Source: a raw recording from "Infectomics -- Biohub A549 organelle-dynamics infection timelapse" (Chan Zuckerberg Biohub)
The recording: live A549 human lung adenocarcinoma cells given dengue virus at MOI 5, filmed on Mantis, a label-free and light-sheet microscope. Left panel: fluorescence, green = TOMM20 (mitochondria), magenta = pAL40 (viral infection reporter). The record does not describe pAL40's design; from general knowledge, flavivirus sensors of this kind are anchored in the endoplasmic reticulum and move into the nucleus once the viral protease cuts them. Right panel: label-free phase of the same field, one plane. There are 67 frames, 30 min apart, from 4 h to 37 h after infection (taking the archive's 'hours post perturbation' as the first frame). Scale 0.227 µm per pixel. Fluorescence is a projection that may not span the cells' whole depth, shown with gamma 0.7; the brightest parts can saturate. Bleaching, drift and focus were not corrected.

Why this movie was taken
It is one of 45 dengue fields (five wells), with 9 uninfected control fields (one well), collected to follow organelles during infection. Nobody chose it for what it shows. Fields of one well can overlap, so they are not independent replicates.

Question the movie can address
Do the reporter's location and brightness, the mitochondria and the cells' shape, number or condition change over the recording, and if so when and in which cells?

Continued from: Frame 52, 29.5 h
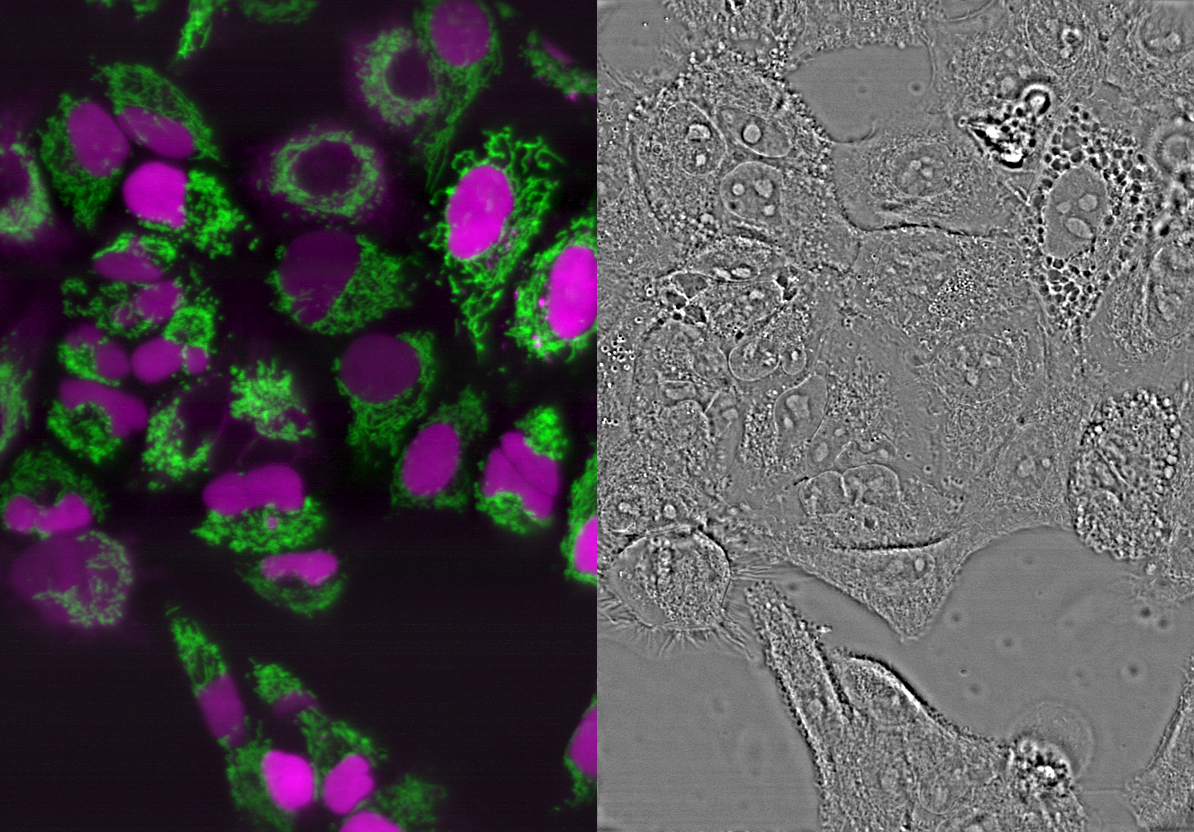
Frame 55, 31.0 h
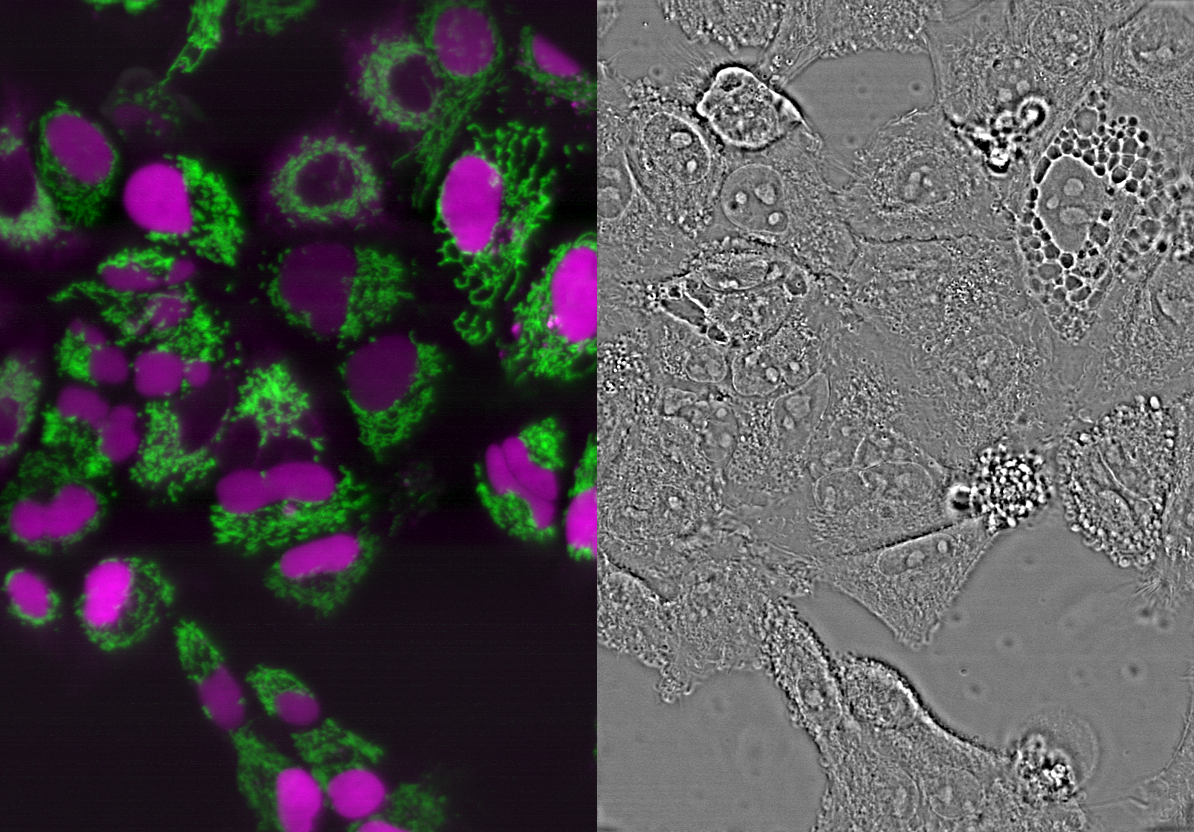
Death is now reaching more protease-positive cells, although division continues beside it. At the right of the main cluster, a flat cell with moderate nuclear pAL40 became a blebbing ball around a shrunken nucleus by 30 h. It lost almost all reporter and TOMM20 signal by 30.5 h, fitting apoptosis followed by leakage or lifting out of the imaged depth. A positive upper-left cell, flat at 30.5 h, is contracted and refractile by 31 h with both signals nearly gone. Earlier mitotic spheres kept visible TOMM20, so death or detachment seems likelier than division.

The seventh divider completes mitosis. Its daughters at 30.5 h hold pAL40 in both nucleus and cytoplasm; by 31 h the cytoplasm has cleared and the nuclei are bright, the clearest support yet for re-import of a cut pool.

The vacuolated cell's bodies enlarge and pack into a foam, suggesting swelling or fusion, with long mitochondria threaded between them. Its nucleus retains pAL40, so the cell is probably still intact.

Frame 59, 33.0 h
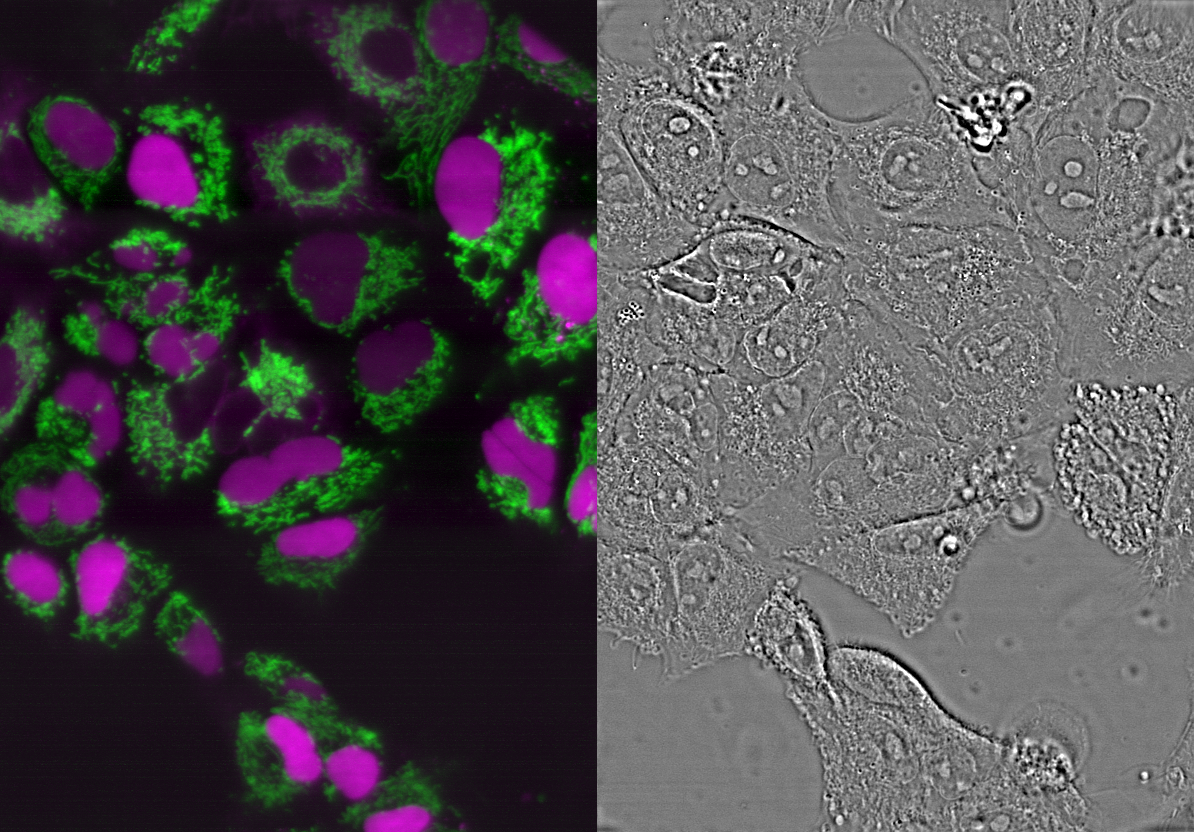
A strongly protease-positive cell survives its vacuolation: the foam was a reversible swelling, not a terminal step. The bodies still filled its cytoplasm at 31.5 h, shrank to two clusters by 32 h, and had nearly all gone by 33 h, leaving a flat cell with intact nucleoli. Its nucleus is still filled with pAL40, but at about 40% below the level at 29 h, so loss or dilution now outpaces fresh cleavage. Such rapid clearing of the bodies argues against lipid and favours fluid-filled compartments, probably swollen endosomes or ER, that emptied or collapsed. As the space reopened, the long mitochondrial threads drew back into a dense, shorter-looking network, supporting displacement over lasting fusion.

The contracted upper-left cell rounded, then broke into debris by 32.5 h without TOMM20 returning or daughters appearing, so it very probably died. The corpse right of the main cluster also disperses, with a translucent bubble beside it at 33 h, as after late membrane rupture.

The tip cell of the lower cluster shortens further inside a knobbly margin, and the droplet-laden cell with two apposed nuclei becomes more granular. Both keep nuclear pAL40 and dense mitochondria, so they look injured but still intact.

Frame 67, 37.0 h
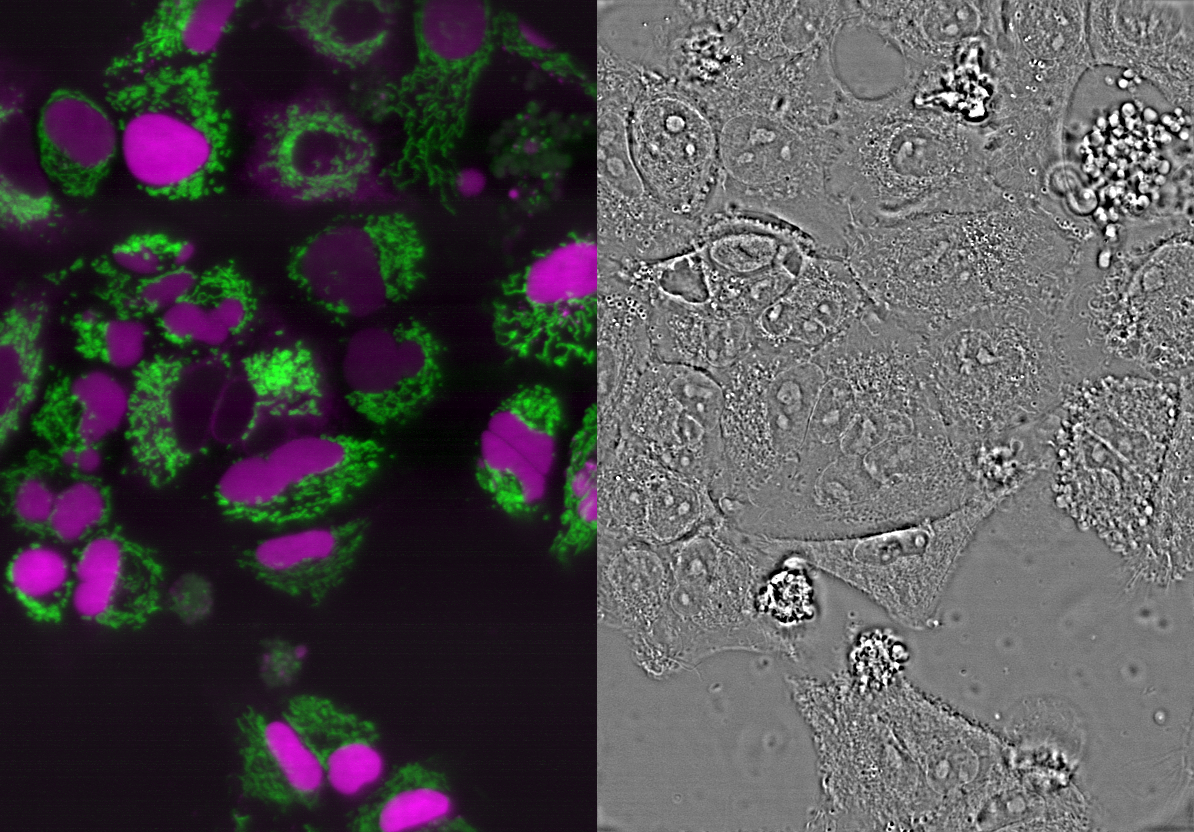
Death now claims three protease-positive cells, two of them sisters. Beside the lower cluster's tip, a weakly positive cell was flat at 34.5 h and a blebbing ball by 35 h; the tip cell followed by 35.5 h, so its long shortening was probably early failure. These two are the daughters born at 18.5 h, and each had lost more than half its nuclear pAL40 since birth. Their deaths within about half an hour of each other, 17 h after birth, suggest that they inherited a similar infection or stress state, though shared surroundings or chance could do the same. Both become compact remnants with little TOMM20 or pAL40.

The cell that had recovered from vacuolation was flat at 35.5 h, a blebbing ball around a rounded, shrunken nucleus by 36 h and a heap of spheres by 36.5 h, with pAL40 in a few round bodies and TOMM20 faint and scattered. This resembles apoptotic fragmentation, perhaps followed by membrane rupture. Its recovery was therefore only temporary. The giant cell also died after vacuolating, so a link is plausible but unproven.

The droplet-laden cell with two apposed nuclei grows larger surface blebs yet keeps nuclear pAL40 and dense mitochondria. The two early-filled cells near the giant cell's former place have faded to about a third of their peak but stay flat. Many other positive cells look intact, and the dim pair's nuclei remain unfilled with reporter at their borders. Death therefore varies between infected-looking cells and does not simply follow reporter brightness.

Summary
Dengue makes its proteins on the ER, where the viral protease probably cuts pAL40 and frees it to enter the nucleus. At 4 h the sensor was cytoplasmic. From about 7.5 h it filled nuclei in several cells, and by 11 h in many. Others followed later: the compact droplet-filled cell by 15.5 h, the multinucleate giant cell gradually between 13 and 19.5 h. A few never filled. The signal was not permanent: two early-filled nuclei faded to about a third of their peak by 37 h while others stayed bright.

Protease-positive cells kept cycling. At least seven probably divided, the last at 29.5–31 h; the reporter dispersed in mitosis and returned to the daughters' nuclei within about an hour. One of these divisions, at 23 h, left two filled nuclei pressed together in one outline, perhaps failed cytokinesis. Most positive cells kept dense, TOMM20-labelled mitochondria for many hours.

Deaths appeared from 20 h, usually as abrupt rounding and blebbing that suggests apoptosis, and about eight were seen. They took a moderately positive cell and a dim one, then the giant cell at 24.5 h and further positive cells from 30 h, including two sisters half an hour apart at 35–35.5 h. Two cells vacuolated first: the giant cell at 21.5–24 h, just before it died, and a strongly positive cell at 28.5–32 h, which recovered its shape by 33 h and broke up from 36 h. Many positive cells still looked intact at 37 h.

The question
Largely. The movie clearly shows pAL40 moving into most nuclei, at a different time in each cell (compare 4, 11 and 19.5 h), while some neighbours stay dim to 37 h. Three uninfected fields showed no nuclear filling at any time, and a field from another infected well did, so the shift goes with infection. A similar sensor began moving about 8 h after dengue infection (PMC9640912). Without a direct viral marker, infection of any single cell remains an inference.

Mitochondria showed no general collapse: marked changes came with mitosis, vacuolation or death, and the denser, one-sided networks could reflect cell shape. TOMM20 also dimmed overall in uninfected fields, so that loss is probably bleaching. Cells divided and, from 20 h, some died (corpses at 27 and 37 h), but migration across the field edges prevents a simple count. Obvious corpses were few in the uninfected fields and numerous in the second infected one. That fits dengue-related death, but all controls share one well and only a few fields were compared.

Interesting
1. Daughters probably inherit cut pAL40. Daughters of positive cells regained nuclear reporter quickly. Daughters of two dim cells stayed largely unfilled, and those of a third, dividing at 8.5 h, filled only gradually over three to four hours, as new cleavage would. I am fairly confident of the pattern, less of its cause. Adding a protease inhibitor just before mitosis, or using an uncleavable sensor, would separate inheritance from new cleavage.

2. The giant cell and a strongly positive cell filled with vacuole-like bodies before they died, one at once and one about four hours after the bodies had cleared. Swollen ER or endosomes seem likely; Zika causes ER-derived vacuoles and paraptosis-like death (PMC6971992). Two cells cannot establish a link. ER and endosome markers with dextran uptake, compared with control cells, would test it.

3. Nuclear pAL40 is neither universal nor permanent. Some cells stayed dim beside positive neighbours, with sensor at their nuclear borders to 37 h; they may have escaped infection, restricted replication or cut the sensor poorly. Two early-filled nuclei faded nearly to that level, perhaps because the sensor was no longer being made or cut, so a dim nucleus late on does not prove a cell was never infected. Staining the same cells for NS3 and double-stranded RNA, plus an interferon-response reporter, would distinguish these.

4. Two sisters born at 18.5 h died within about half an hour of each other some 17 h later. Inherited viral load or stress could set such a clock, but this is one pair and could be chance. Comparing death times of many sister pairs with those of unrelated neighbours would tell.

